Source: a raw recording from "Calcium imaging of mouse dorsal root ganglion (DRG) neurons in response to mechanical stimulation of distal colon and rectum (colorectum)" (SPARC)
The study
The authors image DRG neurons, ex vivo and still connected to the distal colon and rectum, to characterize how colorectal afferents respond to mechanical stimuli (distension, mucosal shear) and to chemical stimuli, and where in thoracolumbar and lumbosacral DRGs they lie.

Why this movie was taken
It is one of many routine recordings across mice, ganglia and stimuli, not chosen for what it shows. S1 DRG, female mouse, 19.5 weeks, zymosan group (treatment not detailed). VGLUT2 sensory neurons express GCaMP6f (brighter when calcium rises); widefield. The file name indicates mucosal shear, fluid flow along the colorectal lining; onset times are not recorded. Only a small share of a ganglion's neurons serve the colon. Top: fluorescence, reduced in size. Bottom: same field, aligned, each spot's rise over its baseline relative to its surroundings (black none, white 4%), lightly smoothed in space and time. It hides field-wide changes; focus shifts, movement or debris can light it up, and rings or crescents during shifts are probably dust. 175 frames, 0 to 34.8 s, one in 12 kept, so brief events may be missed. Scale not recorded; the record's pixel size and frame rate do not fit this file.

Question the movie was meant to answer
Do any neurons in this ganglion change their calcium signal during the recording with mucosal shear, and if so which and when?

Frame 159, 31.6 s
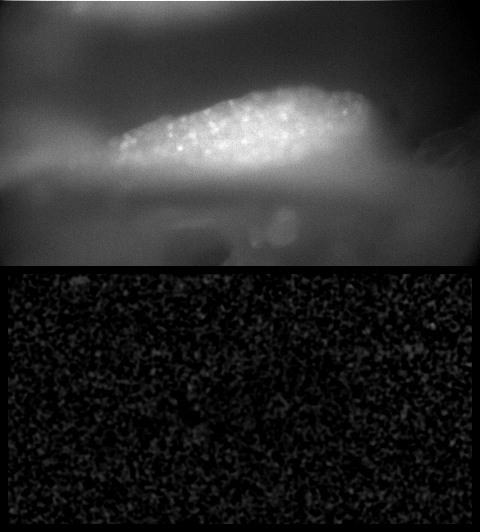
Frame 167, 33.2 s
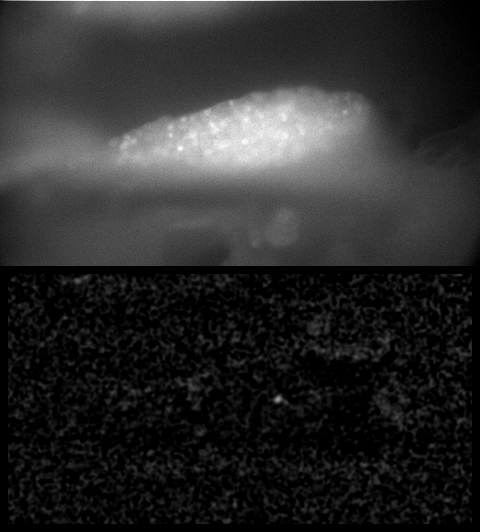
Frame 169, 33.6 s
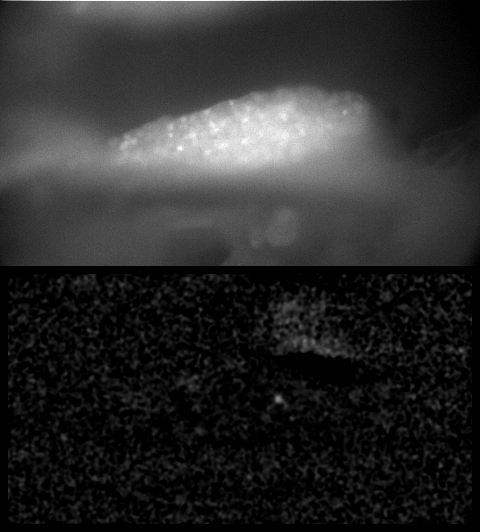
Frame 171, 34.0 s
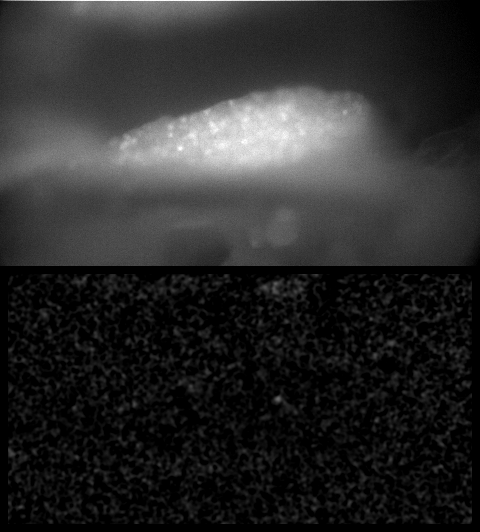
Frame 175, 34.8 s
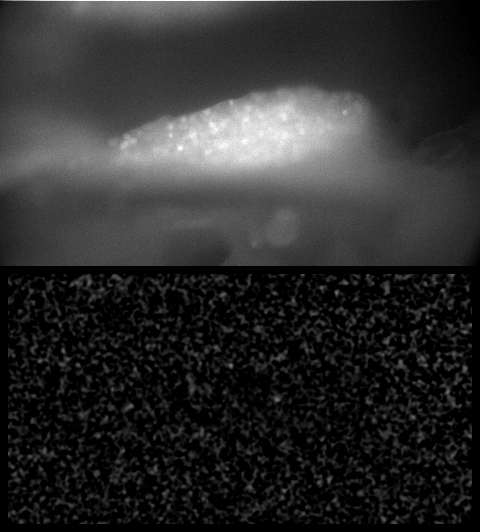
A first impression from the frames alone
A single neuron probably produces a calcium transient in the last 2.6 s of an otherwise quiet ganglion. Seen: a compact spot is hinted at by 32.2 s, visible at 32.8 s, peaks near 3% at 33.2 to 33.4 s, weakens by 34.0 s and is still faintly present at 34.8 s, always in the same place. It is the largest compact, soma-like change in the ganglion. Established: an invading spike burst would raise somatic calcium quickly and clear it more slowly. Inference: this is probably one afferent firing. Its link to shear or to the colon is unknown. The small percentage may reflect dilution by out-of-focus glow.

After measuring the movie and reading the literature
One sensory neuron brightens as the recording ends
In a ganglion that is otherwise nearly silent, one nerve-cell body brightens by about 3% in the last two seconds of a gut-flow recording; this is very probably a real calcium signal of an ordinary kind, but it was seen clearly only once and cannot be tied to the flow.

What this movie cannot settle comes first. Stimulus times are missing, nothing marks colon neurons, one frame in 12 is kept, and the file ends before the signal recovers. Cause and cell class are therefore untested.

What is seen is one event in one soma. A neuron in the middle of this S1 ganglion brightens by about 3.4% over its surround at 33.4 s, stays near 2%, and reads 3% again at 34.6 s. It brightens absolutely while the tissue around it dims, and its bright neighbour does not follow. It is the largest change in the ganglion.

Could processing have made it? The display panel is smoothed and relative, but the rise is present in the raw panel with and without registration, at 2.35% and 2.41%. The raw panel is itself downsized and decimated, which can dilute or miss an event but is unlikely to create one lasting about nine frames in one soma. Movement and dimming are the serious rivals, because both occur at the same time and correlate with the trace. Simulated shifts and defocus change the ratio by at most 0.15%, and two of two earlier dimmings leave the cell unchanged. A model fitted before the event predicts 0.39% where 2.42% is seen. The signal also remains when the field has nearly recovered. I put a real calcium rise at 90%. That spikes caused it is inferred from established GCaMP6f behaviour.

Does it repeat? Not clearly, in any of three other movies of this ganglion. The second shear movie holds a weak candidate in the same place at about 23 s. It looked exceptional in a window I had chosen, but in a search over all windows 1.5-3% of positions do as well. Both distension movies lack an event. Injected copies show that a full-size event would have been found in eight of eight trials, while a half-size one would sometimes be missed. A shear-only, mucosal identity is therefore possible, at about 25%, and spontaneous firing or a neuron unrelated to the colon is at least as likely.

The finding is ordinary. The nearest paper that I opened, PMC6513768, counted 8.3% of 791 colorectal afferents in S1, with 19.7% of those mucosal. PMC7991386 describes shear-evoked transients of low spike rate. Nothing is left as new beyond this cell. A second soma, B, is active in one shear and one probable distension movie. PMC6513768 found no muscular-mucosal afferents in S1, but without stimulus times B is only a lead.

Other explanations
(1) Movement, focus or dimming: about 6%. For: the coincidence and correlations above. Against: simulations, 2 of 2 earlier dimmings, the pre-event model and persistence after brightness nearly recovers. Real axial movement revealing a deeper cell was not simulated.
(2) Drifting disturbance: about 4%. For: dimming from 32.4 s, which may be the same object, precedes the clear spot. Against: the visible patch (frames 167-171) lies above the ganglion and moves off, while the spot stays fixed and outlasts it.
(3) Real, but spontaneous or not serving the colon: at least as likely as a shear response. For: no stimulus timing; few S1 neurons serve the colon; no clear repeat. Against: only the weak candidate in the other shear movie.
(4) A neighbouring or deeper soma blurred into this spot: possible, untested.

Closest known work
PMC6513768 (nearest; opened in passages): same lab, mouse line and stimuli, 8 male and 6 female mice. 8.3% of 791 colorectal afferents lay in S1, and 19.7% of those were mucosal. Same: sparse S1 somata with small GCaMP6f transients during shear. Differs: 100 frames/s, classified by stimulus response; no zymosan in the passages read.
PMC7991386 (opened in passages): closely related two-plane rig, same classes, male mice.
PMC6288476, review: found, not opened.
Left as new: nothing beyond this one cell.

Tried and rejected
Shift, blur and sharpening simulations; frames 67 and 95 as natural dimming controls; shift and brightness regression.
Repeat in Lyr2_3s: in a window I chose after seeing a hint, it ranked in the top 0.01-0.2%. In a search over all windows it ranks 2.75% by amplitude and 1.55% by z (best start frame 115), so it is only a weak candidate. Its mean there is +1.18% against -0.05% predicted from shift and brightness, SD 0.48.
Distension movies: ordinary rank, 30-32% by amplitude and 54% and 13% by z, although one chosen window in Lyr2_2d had a footprint rank of 0.45%. Injected full-size events were found in 8 of 8 trials (top 0.2-0.8%). Half-size events ranked 0.9-6% by amplitude and 0.2-1.4% by z. So a full-size event in A is excluded at this sampling, and a weak one is not well excluded.
Withdrawn from my first draft: "starts earlier than the disturbance", a mucosal likelihood of 45%, and 4 of 5 movies.

